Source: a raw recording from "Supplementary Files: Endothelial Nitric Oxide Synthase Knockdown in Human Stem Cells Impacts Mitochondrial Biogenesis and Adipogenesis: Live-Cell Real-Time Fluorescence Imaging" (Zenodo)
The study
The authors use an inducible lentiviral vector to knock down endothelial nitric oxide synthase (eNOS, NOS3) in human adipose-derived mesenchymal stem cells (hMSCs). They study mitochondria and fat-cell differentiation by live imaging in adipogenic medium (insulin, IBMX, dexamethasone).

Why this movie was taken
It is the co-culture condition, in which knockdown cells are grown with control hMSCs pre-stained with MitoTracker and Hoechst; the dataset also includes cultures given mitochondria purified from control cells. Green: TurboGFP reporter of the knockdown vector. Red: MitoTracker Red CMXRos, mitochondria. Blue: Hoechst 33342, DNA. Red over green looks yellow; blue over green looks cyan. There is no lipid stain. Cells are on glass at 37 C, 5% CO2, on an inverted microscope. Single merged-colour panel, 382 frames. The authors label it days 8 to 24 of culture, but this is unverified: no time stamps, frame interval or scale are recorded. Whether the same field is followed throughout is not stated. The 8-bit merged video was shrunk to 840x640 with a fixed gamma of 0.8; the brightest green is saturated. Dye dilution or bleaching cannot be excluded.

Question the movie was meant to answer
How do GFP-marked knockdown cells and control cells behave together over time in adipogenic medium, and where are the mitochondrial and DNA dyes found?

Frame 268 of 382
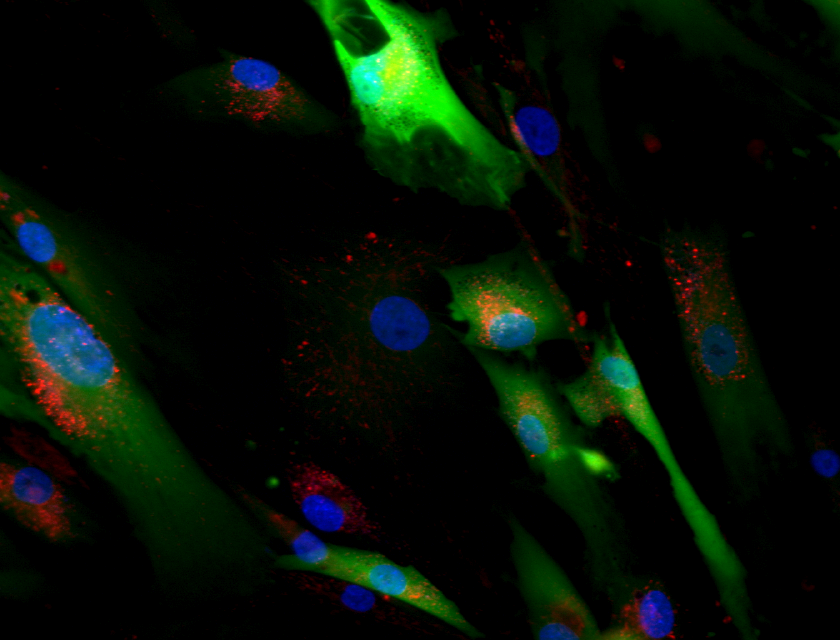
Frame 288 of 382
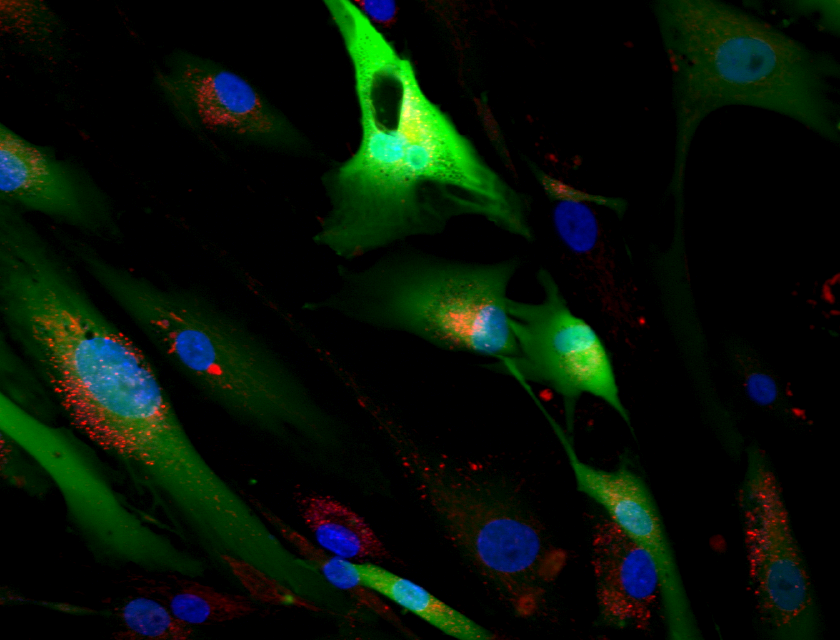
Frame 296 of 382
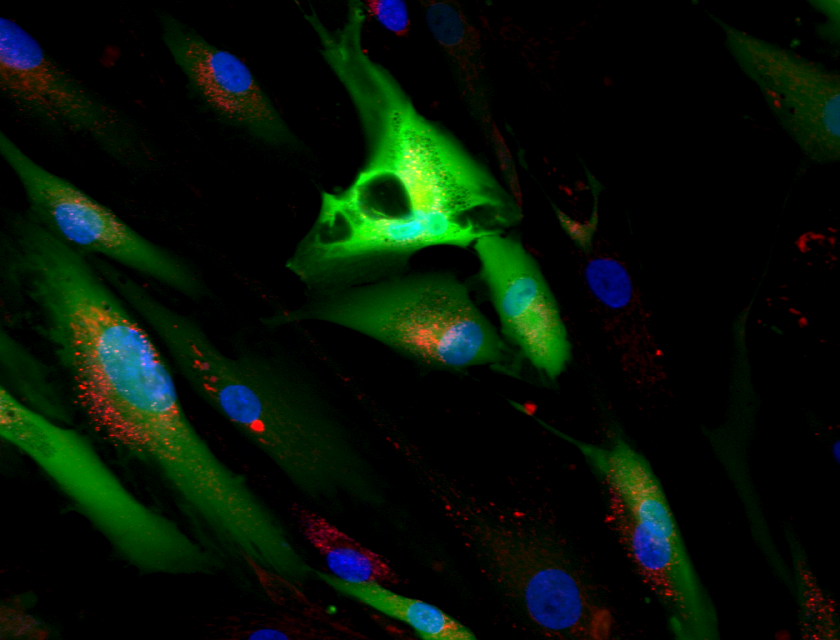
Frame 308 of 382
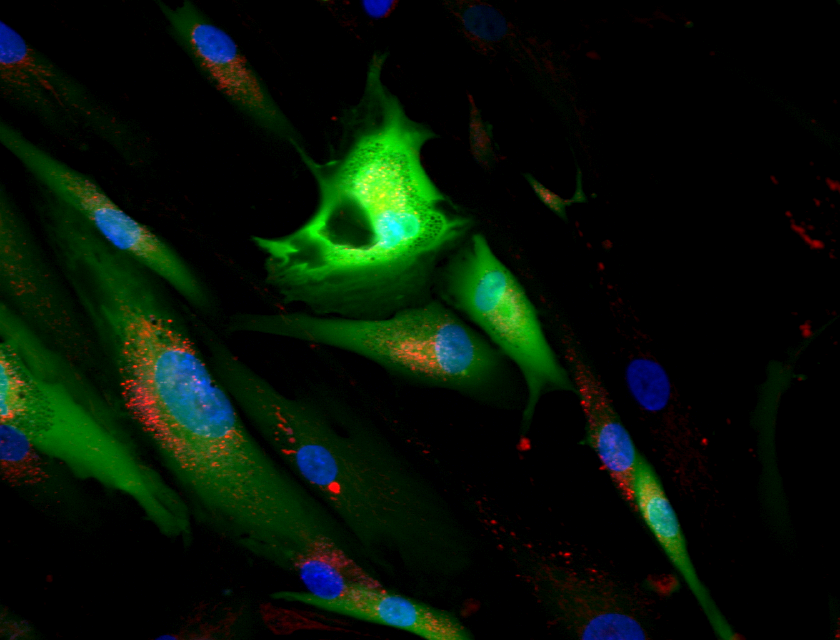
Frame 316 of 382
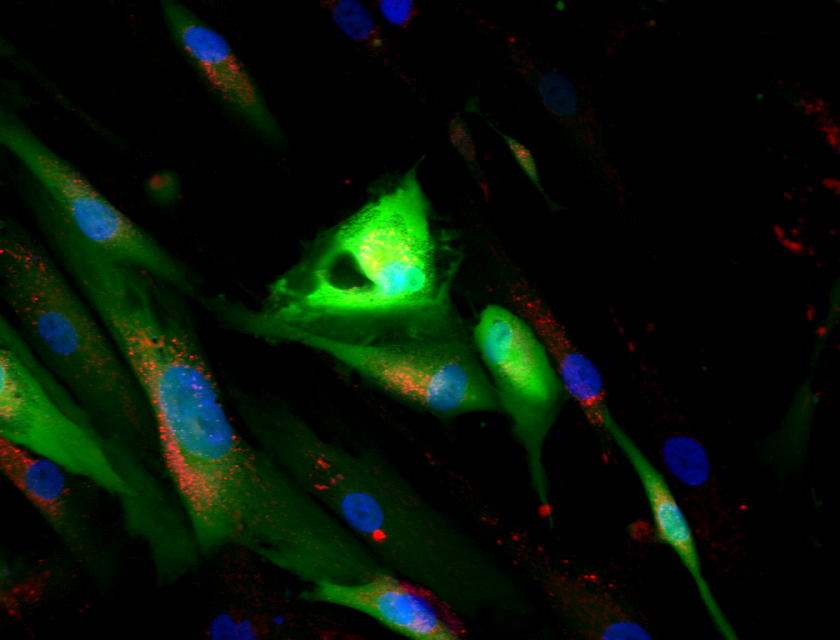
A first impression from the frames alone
A possible through-cell opening persists for over 100 frames in a migrating cell. Seen: a gap crossed by strands becomes one dark oval, travels with the nuclei, turns angular under apparent tension, changes axis and stays open to the end. It is nearly as dark as glass and darker than the thin sheets. Established: in endothelial cells, raised cAMP or RhoA inhibition can open transcellular macroapertures, which usually reseal. IBMX raises cAMP. Inference: this medium may lower contractility enough to open the cell body, with a reinforced rim preventing closure. Two arms of the cell may instead have closed around bare glass, or it may be a tall vacuole.

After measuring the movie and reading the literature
Persistent dark gap in one migrating cell
In one bright cell a dark patch beside the nucleus stayed for the last 115 frames of the movie and moved with the cell, but the images cannot settle whether it is a hole through the cell, a thin covered window or an enclosed body.

The tests that would decide this finding, a confocal stack with membrane dye and dextran, phase contrast or a lipid stain, cannot be run on this video. The one that could, a model of blur from the bright rim, came out indecisive.

What is seen, in 1 cell: a bright GFP-marked cell enters from the top of the field carrying a dark gap beside its nucleus. The gap is cut by the field edge when first visible at 260-261, so its origin was not filmed. Strands cross it at 267-274, then it becomes one patch, segmented in 115 of 115 frames to the end. It travels with the cell, turns by about 110 degrees and contains no mitochondrial or DNA signal. Its area is steady, with block medians of 879-923 pixels. It is the only large enclosed gap the search found.

The first reader called it nearly as dark as glass. As displayed it is not: glass is clipped to zero and the gap never falls below 14. I first took this as evidence of a covering layer. Fitting the glow outside the cell weakens that. With no correction, the floor exceeds predicted haze in 28 of 34 frames; allowing for saturation and a subtracted black level, in only 14-16 of 34. A cruder fit also lets haze supply most of it. The floor falls toward the centre in most frames, as haze would, and no true opening with an equally bright rim was found as a control.

What still favours a cover is structure inside the gap: specks at 286-297 and a crease at about 299-313 move with the cell, while a real gap between cells beside it reads black. These could also be strands or rim edges, and the neighbouring rim is dimmer. I put a covered window or enclosed body at about 60% and an opening onto glass at about 35%. The steady area suits an enclosed body; the strand-crossed start and the late weakening of the rim suit a thin window. Rigidity was not shown.

The source paper reads such black areas in this co-culture as lipid bodies and may show this cell; I could not view its figures. Nothing here stains lipid. Endothelial macroapertures, the nearest true holes in the papers opened, are transient and reseal. IBMX, contractility and a reinforced rim are untested: there is no untreated comparison and no actin or membrane label. The gap and its persistence are real; what it is remains open.

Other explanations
1. Opening onto bare glass, either through the cell or by arms closing round glass; the two cannot be separated because the origin is off field (about 35%). For: haze can supply the floor signal; no red or blue inside. Against: specks and crease carried with the cell; the neighbouring real gap is black, though its rim is less bright.
2. Lipid body, the authors' reading of such black areas (part of (b); about 9%). For: adipogenic medium, constant area. Against: angular elongated outline about 50 x 28 px, while lipid drops are normally round (established knowledge); strands at the start. No lipid stain.
3. Fluid vacuole (part of (b); about 9%). For: deformable, constant area. Against: sharp corners; no fusion or growth seen.
4. Engulfed angular solid (part of (b); about 7%). For: angular outline, turns with the cell. Against: nearly round at 298-302; outline and mirror image fit alike (IoU 0.79-0.85 vs 0.79-0.82), so rigidity is not shown.
5. Something else, such as a mixture of partial cover and hole (about 5%).
Splice, repeated frames or a static shadow: excluded.

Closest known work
Nearest opened: PMC7914526 (source paper). Same: black vacuole-like areas in GFP cells late in this co-culture. Differs: read as lipid, without measuring signal, shape or persistence. Left as new: only the description of this one gap's persistence, motion and steady area.
PMC5490010 (opened, passages): endothelial macroapertures under RhoA inhibition or raised cAMP, with an actomyosin ring. Same: large opening in one cell. Differs: described as transient, up to about 10 um in radius, resealing; half closed by 500 s after ablation in controls.
PMC8185649 (opened, passages): WAVE complex at closing transcellular tunnels in ROCK-inhibited HUVECs. Differs: true holes, other cell type, reseal.
Search hits not opened: PMC10959525 (caveolin-1 limits tunnels), PMC9944300 (giant vacuoles as inverse blebs), PMC5407891 (dividing lipid-filled 3T3-L1 cells).
No search hit described a long-lived through-cell hole in mesenchymal stem cells.

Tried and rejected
My first draft held that the gap was closed at about 80%; the added haze models did not support that strength, so it is now 60%. First tracker failed, replaced by seeds from the views. Rigid-body test: an equal ellipse gives IoU 0.90 and the mirror fits as well. Nucleus area as control failed (CV 0.40, bodies merge). Averaged floor texture showed no pattern persisting over the whole interval. Cell-in-cell: nothing in red or blue. The flat profile at 346 is not general: the floor falls inward in most frames.

Processing: the 8-bit merge, green saturation, clipped black level, downsizing and gamma cannot create a dark patch that moves and turns with a cell. They can decide how dark its floor looks, which is why open or closed stays undecided. Widefield projection adds light from above and below the focal plane.

